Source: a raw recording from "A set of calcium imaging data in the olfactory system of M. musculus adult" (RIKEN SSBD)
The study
In vivo two-photon GCaMP imaging of sensory neurons, their axon terminals in glomeruli, and mitral/tufted cells in adult mice. The collection was made to compare activity during nasal airflow (natural breathing, artificial sniffing or continuous flow) and during odors at several dilutions.

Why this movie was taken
It is one odor recording of many, not chosen for what it shows. A living, tracheotomized mouse has GCaMP3 (brighter when calcium rises) in mitral/tufted cells, here probably their dendrites in glomeruli (inferred). Odor: butyric acid, 1:100 (from the file name). Artificial sniffing, one cycle per 0.6 s (inferred). Stimulus times are not recorded; onset near 55 s is inferred from sampled trials of the series. Both panels show the same 509 x 509 µm field. Left: fluorescence. Right: dF/F against the 48-53 s mean; black no change, red to yellow to white increase, blue to cyan decrease. 88 frames, 0.429 s apart, 39.9-77.3 s of an 81 s recording. Three-frame running mean, spatial blur, no motion or bleaching correction; too slow to resolve sniffs, so flicker or banding may be aliasing.

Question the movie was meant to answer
Does calcium signal change around the odor period, and if so where, when and in which direction?

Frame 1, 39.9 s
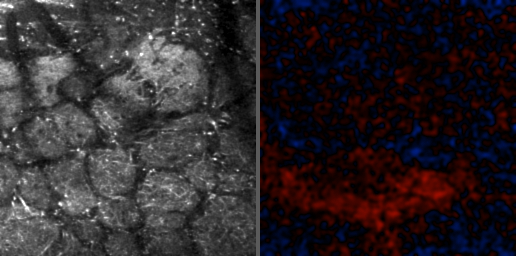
Mitral and tufted cells fill this patch of olfactory bulb with their dendritic tufts, and GCaMP3 in those tufts probably gives most of the signal. The tufts pack into rounded glomeruli, with fine branching processes visible inside several of them; the dim seams between are probably periglomerular cell bodies and other unlabelled tissue, and the dark, unlabelled bands crossing the tissue are probably blood vessels. In the mouse, sensory neurons expressing the same odorant receptor converge on a few glomeruli and release glutamate onto these tufts, while periglomerular and short-axon cells limit the response. Calcium there reports both synaptic drive and spikes invading the dendrites. Butyric acid should therefore recruit only some glomeruli, and inhibition could lower calcium in others.

Now, about 15 s before the inferred odor onset, the network is at rest but rhythmically ventilated. Glomeruli differ in resting brightness, which may reflect expression or depth as much as activity. Calcium is modestly above the reference level in a strip spanning several neighbouring glomeruli, with only weak, patchy differences elsewhere. Sensory neurons also respond to airflow itself, so the strip could be sniff-driven activity, but its indifference to glomerular borders fits slow line scanning catching one sniff phase. It is not evidence of odor coding.

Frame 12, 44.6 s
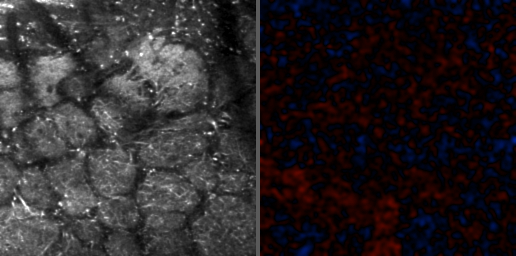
The mitral and tufted cells are still in their pre-odor state, and their tufts show small spontaneous or airflow-driven calcium fluctuations rather than a sustained response. The elevation spanning several glomeruli weakens within about a second. Near 41.6 s calcium stands out mainly in one glomerulus, the one with conspicuous bright processes, then falls back. Around 42.5-42.9 s the small glomerulus beside it dips below reference, and by 44.6 s only faint rises remain in other nearby glomeruli.

These later patches roughly follow glomerular outlines, so my earlier view that the activity ignores borders was too strong: part of it is probably real tuft activity. Tufts in one glomerulus share sensory input and, from other work, are coupled by gap junctions and glutamate spillover, which would make them rise and fall together. Aliased sniff responses could still set the apparent timing. The dip need not be inhibition; it may only be lower drive than during the reference period.

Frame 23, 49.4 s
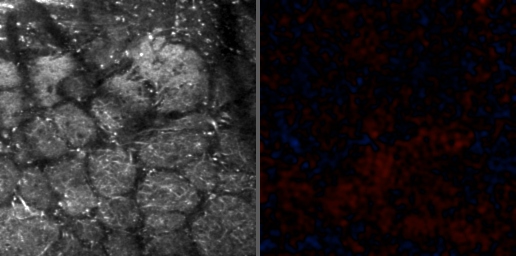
The mitral and tufted tufts remain in their pre-odor state, with brief calcium fluctuations that move among glomeruli and do not build into a sustained response. Around 45.5-46.3 s the large, bright glomerulus rises faintly, and weak activity spreads through several others. At 47.6 s the clearest contrast appears: calcium rises in a glomerulus rich in bright processes, its outline largely matching the glomerular border, while the small glomerulus next to it and some adjoining tissue fall below reference. Within about a second both changes are gone.

This supports tufts within one glomerulus sharing their drive. The opposite sign next door could reflect lateral inhibition through periglomerular or short-axon cells, but glomeruli sampled at different sniff phases would look similar. By 49.4 s there is only a weak, broad rise. The quiet at 48.5 s is not evidence of a calmer network, since these last frames fall within the reference period.

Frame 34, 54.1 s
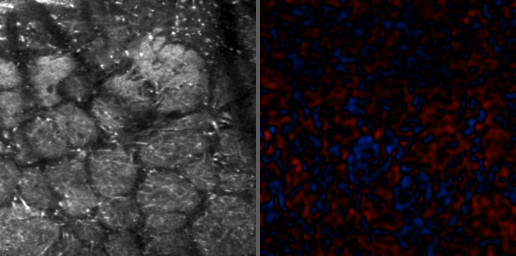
The mitral and tufted cells still show no clear odor response, and the most abrupt events here are probably two brief movements of the brain. Until about 51.1 s their tufts only flicker weakly around the reference level, as expected within the reference period. At 51.9-52.8 s, a narrow band of paired rises and falls cuts straight across many glomeruli. Calcium in separate tufts would not align that way; a jolt lasting part of a single scan, spread over three frames by the averaging, would, perhaps from breathing through the tracheal tube or a small body movement. From 53.2 s similar fine pairs outline structures over much of the lower field, fitting a second, wider displacement of roughly 2 µm.

The tufts of one round, central glomerulus dip about 4% at 53.2 s, closely following its border, but are only about 1% below reference at 53.7-54.1 s. The dip is no larger than the spontaneous fluctuations seen earlier and coincides with the displacement, so it is not evidence of inhibition and cannot be called odor-evoked.

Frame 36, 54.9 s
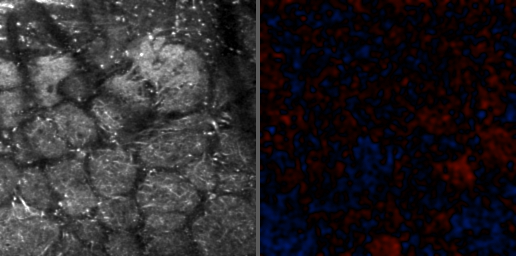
The tufts are separating into glomeruli with slightly raised and lowered calcium, but the changes are still weak enough to be pre-odor fluctuation. The fine paired edges largely vanish at 54.5 s after three frames, so the displacement probably lasted about one scan and the tissue is back near its reference position. What remains is more glomerular in outline. Calcium rises about 5% at 54.5 s in a glomerulus at one side of the field (called lateral-edge here, although the anatomical orientation is unknown), then by 54.9 s stands out at about 8% in its small neighbour with radiating processes, with a weaker rise in another at the field's lower margin. The large lower-left glomerulus falls below reference from 54.5 s, and the large lower-right one goes from slightly above to below by 54.9 s.

The central glomerulus is only 2-3% below reference, within its earlier fluctuations. Opposite signs could reflect selective input plus periglomerular or short-axon inhibition, or merely different sampled sniff phases. With odor onset only inferred near 55 s and the 54.9 s frame averaging in the scan after it, whether these changes persist will be more telling than this moment.

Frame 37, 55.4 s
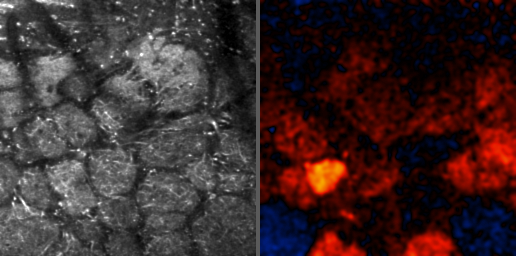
The mitral and tufted cells have now probably begun their odor response: within one frame step, calcium climbs far above any earlier fluctuation in a few glomeruli. The strongest rise fills one left-sided glomerulus, which also brightens in raw fluorescence. It stops sharply where the tissue continues below, so what looked like one large glomerulus is probably two, with separate receptor input. The lateral-edge glomerulus and its neighbour with radiating processes strengthen, and two at the lower margin join them. This selectivity fits glutamate release from sensory neurons whose receptors bind butyric acid. Weaker rises elsewhere could be low-affinity input, airflow or out-of-focus light.

The two large lower glomeruli remain below reference, now more uniformly, consistent with inhibition or reduced drive. The central glomerulus has risen slightly above reference, so its earlier dip was not the start of lasting suppression. Frame averaging blurs the true onset.

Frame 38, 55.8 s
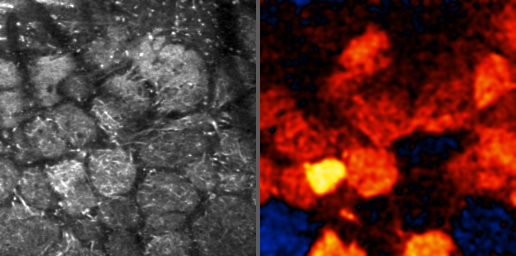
The odor response is recruiting more glomeruli, although much of its apparent buildup is frame averaging. Displayed calcium in the left-sided glomerulus climbs from 54 to 100%, with the two at the lower margin also doubling. These growing steps are what a three-frame mean makes of an abrupt jump within about one scan, so they do not show drive accumulating. The round central glomerulus behaves differently: its tufts go from near reference to a 39% rise that fills their outline and brightens their raw fluorescence, a step larger than the one before, which fits drive reaching full strength about one scan later. A dim glomerulus beside the large bright one lags in the same way, and a wedge-shaped one at the field's edge joins them. Later recruitment could reflect lower-affinity receptors or slower input, though sniff sampling could also stagger the onsets.

The small glomerulus with radiating processes, among the first to rise, gains nothing more. The two large lower glomeruli stay below reference, the left one slightly deeper. The elongated glomerulus also stays slightly low, although calcium rises in the fibrous processes along its upper border. Such a sharp boundary argues against uniform out-of-focus light or a general airflow effect; the low glomeruli probably lack butyric acid input or are inhibited locally.

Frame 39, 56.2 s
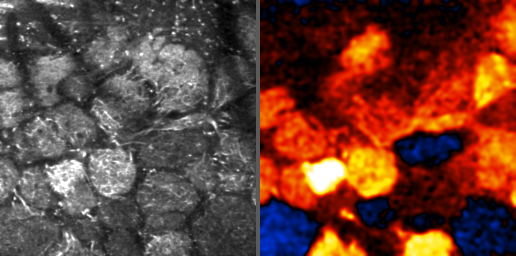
The odor response now runs in opposite directions: some glomeruli reach strong excitation while others fall further below reference. The left-sided glomerulus nears the top of the dF/F scale by a last equal step, as frame averaging of one abrupt jump would give, so its ramp says little about buildup across sniffs. The central one (69%), the wedge-shaped edge one and the upper corner rise strongly too, partly through genuinely later onset. The small glomerulus with radiating processes does not follow: it has stopped rising at about 20% while its neighbours climb, so its first response was already spent or checked.

The elongated glomerulus drops from slightly to clearly below reference (about -7%), just as calcium increases in the fibrous processes along its border. A small, dim glomerulus beneath the central one and part of another nearby also dip, and the large lower-left one deepens to about -14%. Decreases that grow alongside neighbouring excitation fit lateral inhibition through short-axon and other interneurons. However, other work found that suppressed calcium in these cells nearly always accompanies less glutamate onto their dendrites [PMC8059884], so reduced sensory release is at least as likely. Light from active neighbours would mask such drops, so they may be underestimated. The large, bright upper glomerulus rises only weakly, so high resting fluorescence does not predict odor sensitivity.

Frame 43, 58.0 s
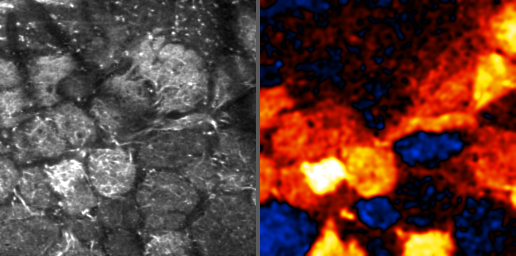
The odor response is now splitting into transient and sustained parts. The dim glomerulus beside the large bright one holds its rise until about 56.7 s, then loses about half by 57.1 s, most by 57.5 s, and is near reference by 58.0 s. The oblique processes above the central glomerulus fade over the same time. The small glomerulus with radiating processes is transient too: its early rise of about 20% collapses to near reference by 56.7-57.5 s, before a slight gain at 58.0 s. Such fast falls, which may approach GCaMP3's own decay, suggest drive to these tufts dropped sharply, perhaps through receptor neuron adaptation, GABA acting on their terminals, or inhibition of the tufts.

The left-sided and two lower-margin glomeruli stay high, the central one declines only partly, and the glomerulus at the upper corner keeps climbing. This argues against a general loss of stimulus or signal. Suppression also diverges: the small glomerulus beneath the central one falls further, the elongated one stays low, and the large lower-right one drifts slightly back toward reference. Inhibition or lost input therefore probably follows its own time course in each glomerulus.

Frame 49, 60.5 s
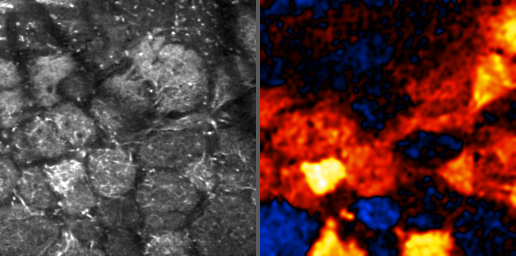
The odor response is now adapting in some glomeruli while one glomerulus is recruited a second time. The small glomerulus with radiating processes, beside the lateral end of the elongated, suppressed one, rose briefly at onset and had fallen to near reference. Its tufts now gain calcium steadily, from about 11% at 58.0 s to 46% by 59.7 s, and show bright branching processes in raw fluorescence. A second rise this late, starting about 2.5 s after the first responses, and this progressive is hard to blame on frame averaging or sniff aliasing. It could reflect slowly building input, since sensory glutamate release in some glomeruli facilitates over successive inhalations [PMC8059884], or release from inhibition.

Meanwhile the central glomerulus, the lateral-edge one and the fibrous processes fade gradually, consistent with receptor adaptation or growing inhibition, whereas the left-sided glomerulus dims only modestly and the two lower-margin ones stay high, arguing against simple odor withdrawal. The elongated glomerulus drifts toward reference as the processes along its border fade, which fits easing lateral inhibition but does not prove it. The small glomerulus beneath the central one stays suppressed although its neighbour weakens, so suppression does not simply track the nearest excitation.

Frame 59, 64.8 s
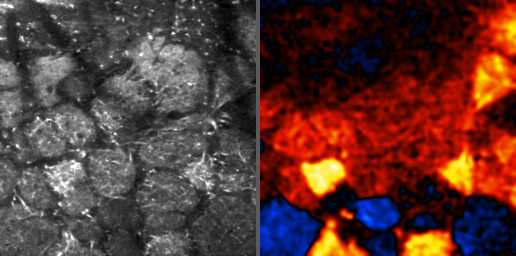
The odor response is settling into a sustained pattern, while one suppressed glomerulus reverses sign. The tufts of the elongated glomerulus climb through reference near 61-62 s and reach about 20% above it by 64.8 s. The late-recruited glomerulus beside it gains calcium over the same seconds, from about 57 to 88%, and levels off near 63 s, so the suppression did not scale with this neighbour's excitation. Fading inhibition unmasking weak input, or slowly facilitating sensory release, could explain both rises. By 64.8 s a weak elevation crosses glomerular borders and picks out fine processes, so out-of-focus light or a slow focus shift may add to it. Two repeat trials of the same odor show the elongated glomerulus crossing above reference too, however, so a chance focus shift is unlikely to explain its reversal.

The central glomerulus keeps fading, probably through adaptation, whereas the left-sided and lower-margin ones stay high, suggesting odor is still being delivered. Suppression persists beneath the central glomerulus and in the large lower-left one. The large lower-right one drifts below reference again from 64.0 s, so its earlier recovery was only temporary.

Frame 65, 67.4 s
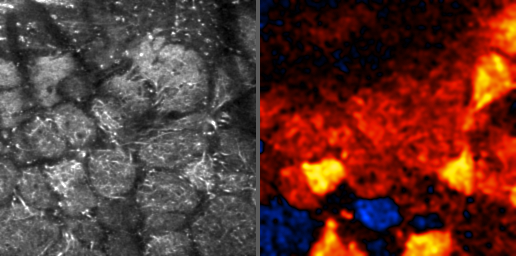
The odor response holds a plateau for about two seconds, then may be starting to relax. Until about 66.6 s most excited and suppressed glomeruli keep nearly constant levels, so receptor drive and local inhibition seem close to steady state; only the elongated glomerulus still creeps upward. In the last step, to 67.4 s, the left-sided and one lower-margin glomerulus dim within unchanged outlines. The large lower-left glomerulus loses about half of its suppression, and the large lower-right one goes from just below to slightly above reference.

Excitation and suppression shrinking together would fit falling receptor drive with less lateral inhibition, perhaps as odor delivery ends. Bleaching alone would not lift suppressed glomeruli. However, the glomerulus beneath the central one stays clearly suppressed, the late-recruited and wedge-shaped edge glomeruli dim only slightly, and the tufts with oblique processes above the central glomerulus rise slightly. A new sniff phase or small focus change could explain such a mixture, so one step does not yet establish odor offset.

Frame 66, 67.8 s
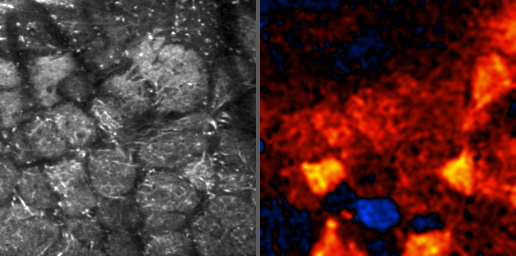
The odor response now looks more like the start of a decline: the step at 67.4 s continues and reaches nearly all of the excited glomeruli. Calcium falls again in the left-sided glomerulus, to about 60%, and in both lower-margin ones, which have lost roughly a third to two fifths of their signal since 67.0 s. The wedge-shaped edge, upper-corner and late-recruited glomeruli now drop too. The central glomerulus falls most of the way to reference, and the weak elevation over the elongated one thins. Because odor input is shared, falling glutamate release as odor ends would weaken many tufts together; GCaMP3 decay and frame averaging would spread the fall over several frames.

The large lower-left glomerulus keeps losing suppression and the large lower-right one stays slightly above reference, as expected if lateral inhibition eases too. Yet the glomerulus beneath the central one stays strongly suppressed, and tissue just below the left-sided one dips slightly. Inhibition or lost input there may outlast the odor drive, though a different sniff phase or a small focus change is still possible.

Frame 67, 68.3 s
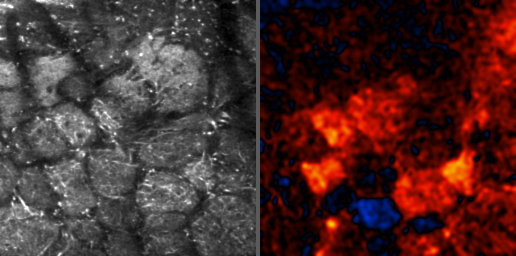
The odor response is now breaking down, making odor offset the most likely explanation for the decline since 67.4 s. Calcium keeps dropping steeply in the wedge-shaped edge glomerulus and in both lower-margin ones, which are down to about 15-20%; the left-sided one keeps falling, while the late-recruited one dims more slowly. Glutamate release from butyric acid-sensitive axons is probably ending, with different residual drive and GCaMP3 decay staggering the losses.

At the same time, the process-rich glomerulus beneath the elongated one rises from 9 to 24% and brightens within its outline, and part of another process-rich glomerulus above the left-sided one strengthens. The large lower-left glomerulus, suppressed during the odor, now crosses slightly above reference as its lower-right counterpart already had. Such opposite changes argue against bleaching or uniform signal loss. They could be off responses, released from lateral inhibition or rebounding after it, but a returning airflow-driven fluctuation would look similar after one step. The elongated and central glomeruli sit near reference, while the one beneath the central glomerulus remains suppressed, so its inhibition or reduced drive outlasts much of the excitation.

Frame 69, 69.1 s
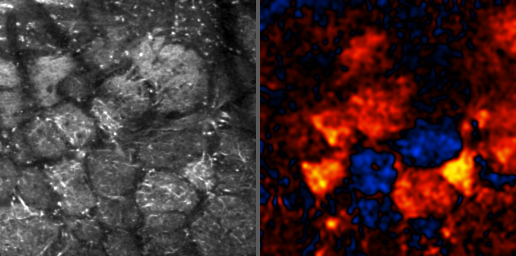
The network is not simply decaying to rest after probable odor offset: it is reorganizing, with new suppression appearing alongside new or renewed excitation. The tufts of the elongated and central glomeruli fall below reference together by 68.7 s and reach about -9% by 69.1 s, both dimming within their borders in raw fluorescence. For the central one, excited early in the odor, this is an undershoot, perhaps from lingering local inhibition or adapted receptor neurons giving less airflow-driven input than before.

Meanwhile the late-recruited glomerulus reverses its decline and brightens from 54 to 76%, tissue at the lateral edge regains calcium, and the dim glomerulus beside the large bright one rises at 69.1 s. These could be off responses or disinhibition. Bleaching cannot explain such fast, opposite changes, and sniff aliasing could only add to them. The suppression beneath the central glomerulus, which I had emphasized as outlasting excitation, is now easing while its neighbour's deepens, so each glomerulus again follows its own course.

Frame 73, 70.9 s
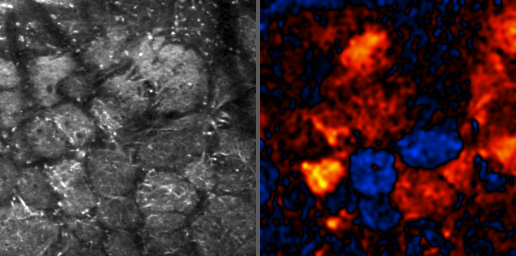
The network holds a distinct post-odor state, assuming odor did end near 68 s: by about 70 s most of its pattern is set rather than decaying to rest. Calcium climbs in the dim glomerulus beside the large bright one until 70.0 s, to about 45%, then levels off. These tufts responded only briefly at odor onset, so they now show an on-and-off pattern, as expected if inhibition held them down during odor and then lifted. The left-sided glomerulus also regains calcium, which residual odor or renewed airflow drive could explain. Lateral tissue and an oblique process there rise too.

The late-recruited glomerulus instead loses half its signal by 70.0 s, ending below where its renewed rise began, so that was a brief burst. The elongated and central glomeruli dim more uniformly, to about -12%, then stay low for a second, favoring lasting inhibition or reduced drive over one sampled sniff phase. Suppression beneath the central one hardly changes, at roughly -5 to -7%, and remains less than half as deep as late in the odor.

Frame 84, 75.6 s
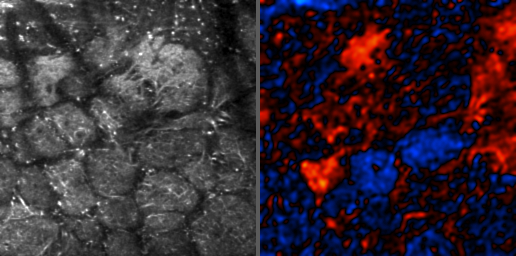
The post-odor excitation is now fading while the suppression holds, so the pattern I called largely set at 70.9 s was only a plateau on the excited side. The late-recruited glomerulus loses most of its remaining signal by 71.7 s and is close to reference by 73 s. The process-rich glomerulus beneath the elongated one stays raised until 71.7 s, then falls toward reference by 75.6 s. The left-sided glomerulus peaks near 71.7 s, then declines to less than half of that, and the dim one beside the large bright one declines more gradually; both remain raised. These seconds-long declines outlast GCaMP3 decay, suggesting waning residual odor input or rebound drive.

The elongated and central glomeruli stay low almost unchanged, although excitation around them shrinks, so ongoing lateral inhibition from these neighbours is a weaker explanation. Adapted receptor neurons giving less airflow-driven input, or long-lasting inhibition, fit better. Suppression beneath the central one weakens after 73.9 s. Fine paired edges accompany a slow tissue drift of about 1 µm, which with bleaching may deepen the weak, diffuse decreases elsewhere.

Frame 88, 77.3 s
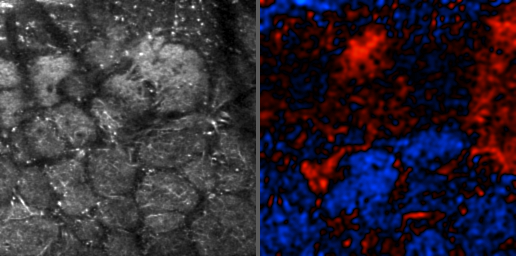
The post-odor state holds until about 76.9 s, then several glomeruli drop together in the last step. The dim glomerulus beside the large bright one starts to fade by 76.9 s. At 77.3 s calcium falls in the left-sided glomerulus, the central one sinks further, and both large lower glomeruli go more evenly below reference. The tufts just below the left-sided glomerulus drop clearly below reference while it stays slightly raised, supporting my view that these are two glomeruli with separate input.

A shared dip fits a trough in airflow-driven input or a different sampled sniff phase; a focus shift is possible too. Bleaching is too slow, and the elongated glomerulus eases slightly rather than deepening, so the loss is not uniform. One step cannot show a new phase.

The network has not returned to its reference state about 9 s after probable odor offset: lateral tissue and the left-sided tufts stay raised, while the central and elongated glomeruli stay suppressed, probably through adaptation or lasting inhibition.

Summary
Mitral and tufted cell tufts gather receptor-specific sensory input in glomeruli, where periglomerular and short-axon cells can limit their response. From 39.9 to 54.9 s, calcium only fluctuated weakly, partly along glomerular borders, with probable one-scan tissue jolts near 52 and 54 s. At 55.4 s a few glomeruli rose abruptly; the ramp over the next frames is largely three-frame averaging of a jump within about one scan. By 56.2 s more had joined, including the central one, while others, including the elongated one, fell below reference.

The dim glomerulus beside the large bright one lost most of its rise by 57.5 s and the central one faded gradually, but the left-sided and lower-margin ones stayed high. The small glomerulus with radiating processes rose briefly at onset, fell to near reference, then rose a second time from about 58 s. The elongated one crossed above reference near 61-62 s. Excitation broke down at 67.4-68.3 s, probably at odor offset. A different pattern followed: the central and elongated glomeruli stayed suppressed to 77.3 s, while lateral tissue, the left-sided and the dim glomerulus stayed raised. Adaptation, inhibition and rebound are plausible causes, but none was tested.

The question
Largely yes. Calcium clearly changes around the inferred odor period, in both directions and by glomerulus. Increases appear at 55.4 s and are strongest in the left-sided, lower-margin and wedge-shaped edge glomeruli (56.2-66.6 s; see 60.5 s), with the late-recruited one joining them; the lateral-edge one peaks early and halves by 60 s. Decreases occupy the glomerulus beneath the central one, the large lower-left one and, early on, the elongated one. Most excitation falls from 67.4 s (see 68.3 s), but altered activity persists at 77.3 s. The 54.9 s frame shows how weak the preceding fluctuations were. Two repeat trials show nearly the same odor-period map (correlation about 0.97) and the same main reversals, but not the same pre-odor fluctuations, so the response is stimulus-locked. Attribution to butyric acid rather than to delivery of the stimulus remains probable: times are unrecorded, there is no blank, and sniff aliasing, drift and bleaching affect the weaker changes.

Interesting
First, the dim glomerulus beside the large bright one responded briefly at onset, then rose again at 69.1-70.0 s. This could be inhibition during odor followed by release. Both rises recur in the repeat trials; the mechanism is uncertain. Vary odor duration, image receptor axons in parallel, and block GABA receptors locally.

Second, the central glomerulus changed from strong excitation to suppression by 69.1 s, lasting to the end. Adapted receptor neurons might give less airflow-driven input, or inhibition might persist. The sign change recurs in both repeats, where the suppression eases by 77 s, so I am less sure of its duration. Compare sniffing with no airflow after odor, using motion-corrected imaging and blank trials.

Third, suppression beneath the central glomerulus persisted as that neighbor faded (60.5-68.3 s), in this trial and the repeats, so it does not simply follow the nearest excitation. Specific inhibitory circuits are one reading. Lost sensory drive is at least as likely, since suppressed calcium in these cells nearly always came with reduced glutamate input in other work [PMC8059884]. Image glutamate or axon terminals there, and silence short-axon cells or activate single glomeruli optogenetically.

